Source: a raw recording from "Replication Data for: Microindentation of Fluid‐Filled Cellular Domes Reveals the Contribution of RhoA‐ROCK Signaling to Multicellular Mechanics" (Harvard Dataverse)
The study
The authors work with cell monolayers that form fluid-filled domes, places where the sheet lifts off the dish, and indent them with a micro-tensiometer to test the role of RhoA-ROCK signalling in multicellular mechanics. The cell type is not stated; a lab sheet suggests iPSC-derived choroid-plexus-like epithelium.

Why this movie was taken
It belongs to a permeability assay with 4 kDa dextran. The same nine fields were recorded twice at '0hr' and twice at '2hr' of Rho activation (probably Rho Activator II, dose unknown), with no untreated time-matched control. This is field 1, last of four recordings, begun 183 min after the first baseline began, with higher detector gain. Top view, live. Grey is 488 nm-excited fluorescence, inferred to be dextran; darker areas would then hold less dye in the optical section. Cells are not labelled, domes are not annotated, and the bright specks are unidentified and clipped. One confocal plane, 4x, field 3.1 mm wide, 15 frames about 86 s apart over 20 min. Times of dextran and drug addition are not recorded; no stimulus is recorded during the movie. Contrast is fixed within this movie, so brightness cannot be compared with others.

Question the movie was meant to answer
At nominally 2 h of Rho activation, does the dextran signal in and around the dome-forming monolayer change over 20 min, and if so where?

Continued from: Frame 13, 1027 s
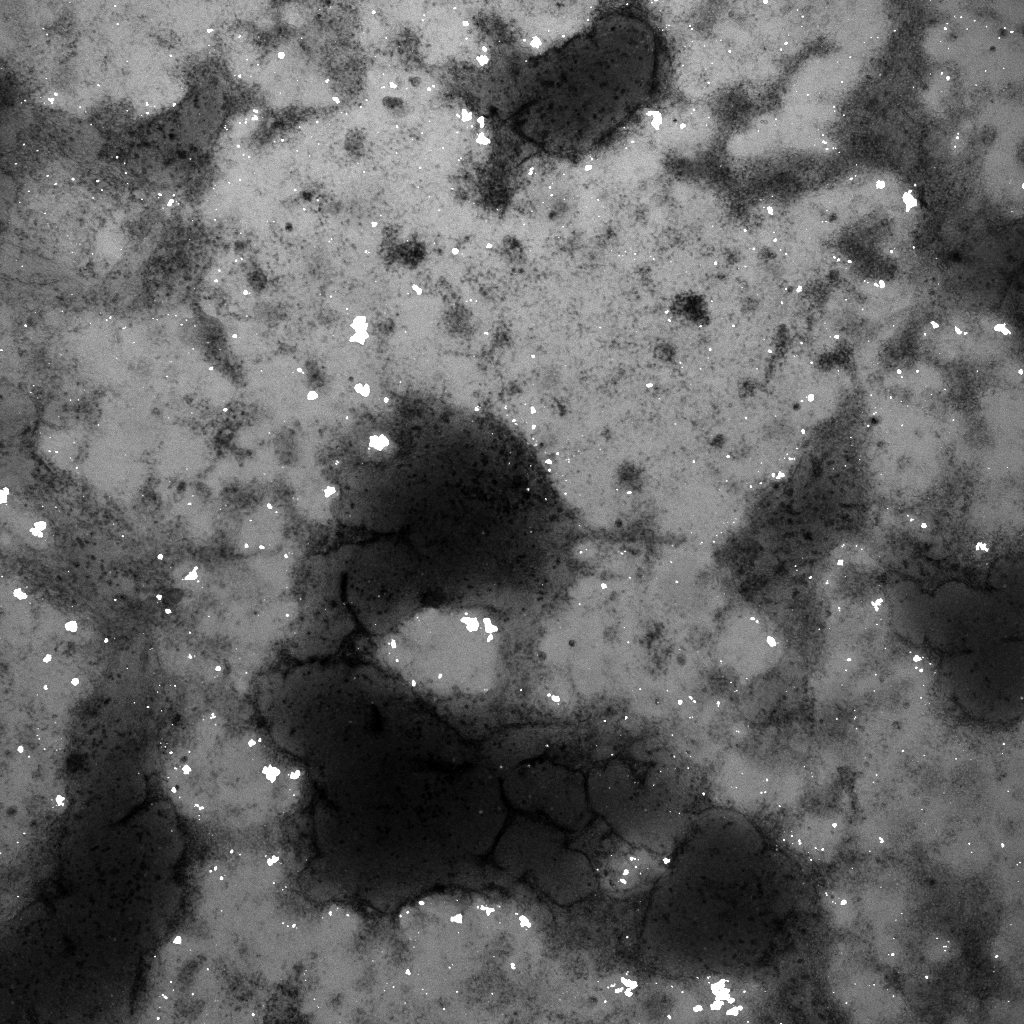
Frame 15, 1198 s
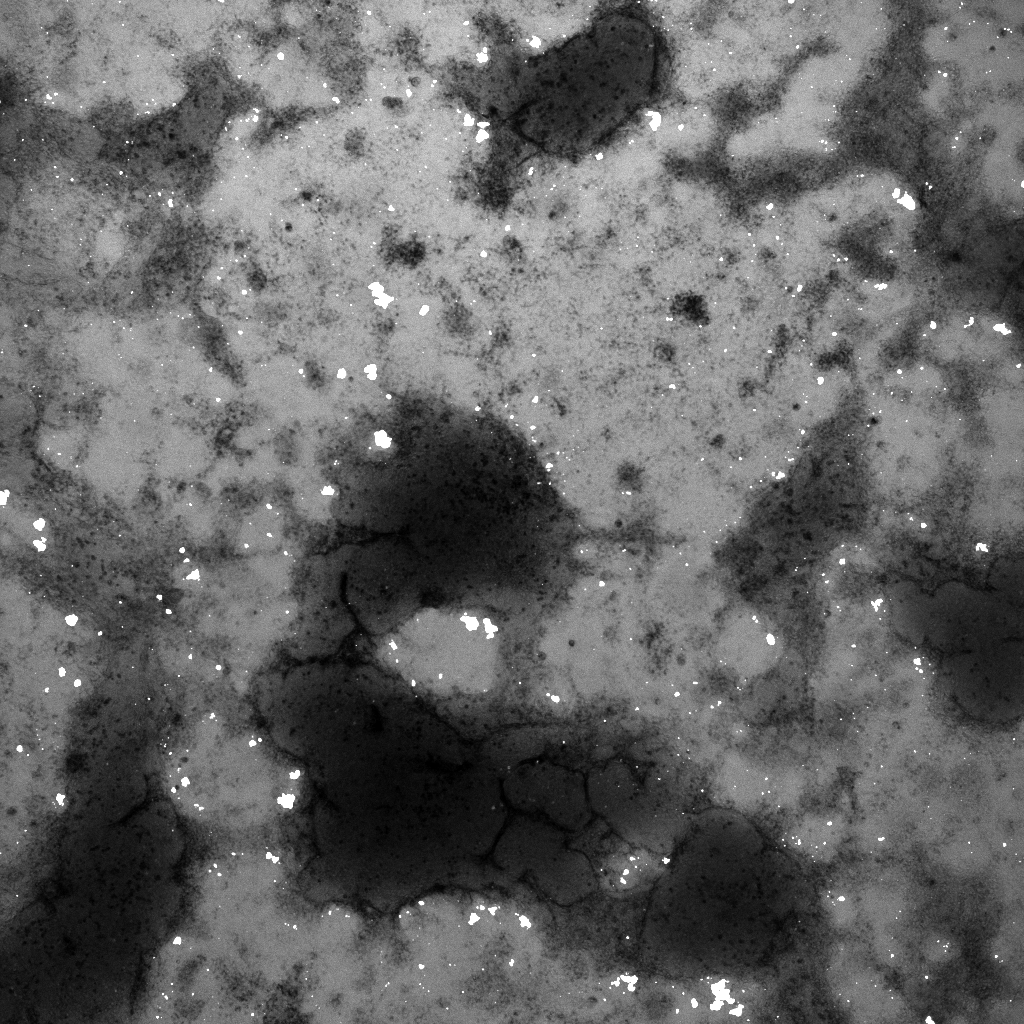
The epithelium ends the 20 minutes with its dextran barrier in place but probably not perfectly tight. The dome-like regions, seams and enclosed dye-rich pocket keep their outlines, with no rupture or contraction. Relative to the bath, however, the oval and lower central regions have brightened by about 15% since the start, the seam-divided part by 13% and the upper central region by only 5%. All remain much darker than the bath. Slow dextran entry would do this, though haze or focus drift could add to it, and neither reading shows whether RhoA activation affected the junctions.

Fluid above probably still circulates. Three aggregates beside the central region shift about 60 to 120 µm away from it, while a smaller neighbour goes the opposite way, perhaps in another layer of the flow.

The aggregate on the dye-rich spot at the central region's flank barely moves, which fits a hollow, though adhesion remains possible. The rounded pocket's clump leaves its lodged neighbour and moves about 100 µm to the dark region's edge, then nearly stops, as it would against a rising dome wall or sticky cells.

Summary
This epithelial sheet, possibly choroid-plexus-like, probably traps fluid beneath raised patches. In other dome-forming epithelia, apical-to-basal transport drives fluid under the cells, and tension in the sheet balances the pressure [PMC10690596]. Native choroid plexus instead secretes from its apical side, through relatively leaky junctions [PMC5508927], so the pumping direction here is unproven. RhoA-ROCK could stiffen domes or pull junctions open, and 4 kDa dextran tests the second possibility.

From 0 to 1198 s, dome-like regions stay poor in dye, with the same borders, seams and enclosed dye-rich pockets, and none ruptures or contracts. Their interiors nevertheless brighten slowly relative to the bath, most in the isolated oval and lower central regions (about 15%) and least in the upper central one (about 5%).

The bath is less still. Loose aggregates travel tens to hundreds of micrometres in differing directions, probably carried by circulating fluid. One apparent union at the central region's flank by 685 s had come apart by 770 s. Another aggregate reached the small dye-rich spot there between 856 and about 942 s and stayed. A clump in the rounded lower pocket reached a dark region's edge by 1198 s.

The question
The signal changes slightly. Outlines stay fixed while the bath brightens about 5% and dome-like interiors gain 10 to 20%, steadily rather than in a jump. Other dye-poor patches of the sheet brighten too, by less where measured. Because regions gain unequally, and seams gain less in absolute signal than the compartments beside them, neither higher gain nor one uniform offset explains it; slow dextran entry is plausible, with haze or focus drift possible contributors. In the nominal 0 h recordings that were compared, dome-like interiors rose by 2% or less over 4 to 9 min, against 2 to 7% in the first 9 min here; the preceding nominal 2 h recording of this field rose 0 to 6%. Detector settings differ and no untreated time-matched control exists, so the movie cannot say that RhoA activation caused this. Dye and drug times are unknown, and one optical plane cannot establish where the lumens are.

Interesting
1. Seams within the lower central region look darker than the compartments they divide, and the compartments differ in shade while slowly brightening. They may be separate lumens taking up dextran at different rates, divided by cell folds. Confidence is low, because out-of-focus dye could add light. Confocal stacks with a membrane dye, plus bleaching one compartment, would test separation.

2. The spot at the central region's flank may be a bath-connected hollow, since an aggregate moves onto it and stays. One also sat there in the second baseline recording, yet the spot was empty and still bright in the third, so its brightness is not the aggregate's. Confidence is moderate, because sticking is possible. Stacks, or a second, larger dextran in the bath, would show whether it opens upward.

3. Aggregates move at roughly 1–5 µm/s in different directions while others stay lodged. Circulating flow above the sheet is likely, and it would help mix apical dextran. Convection is the simplest cause; cilia are less likely, as those of choroid plexus cells are mostly non-motile [PMC4325912]. Bead tracking at several heights, temperature control, cilia staining and a cell-free dish would separate them.

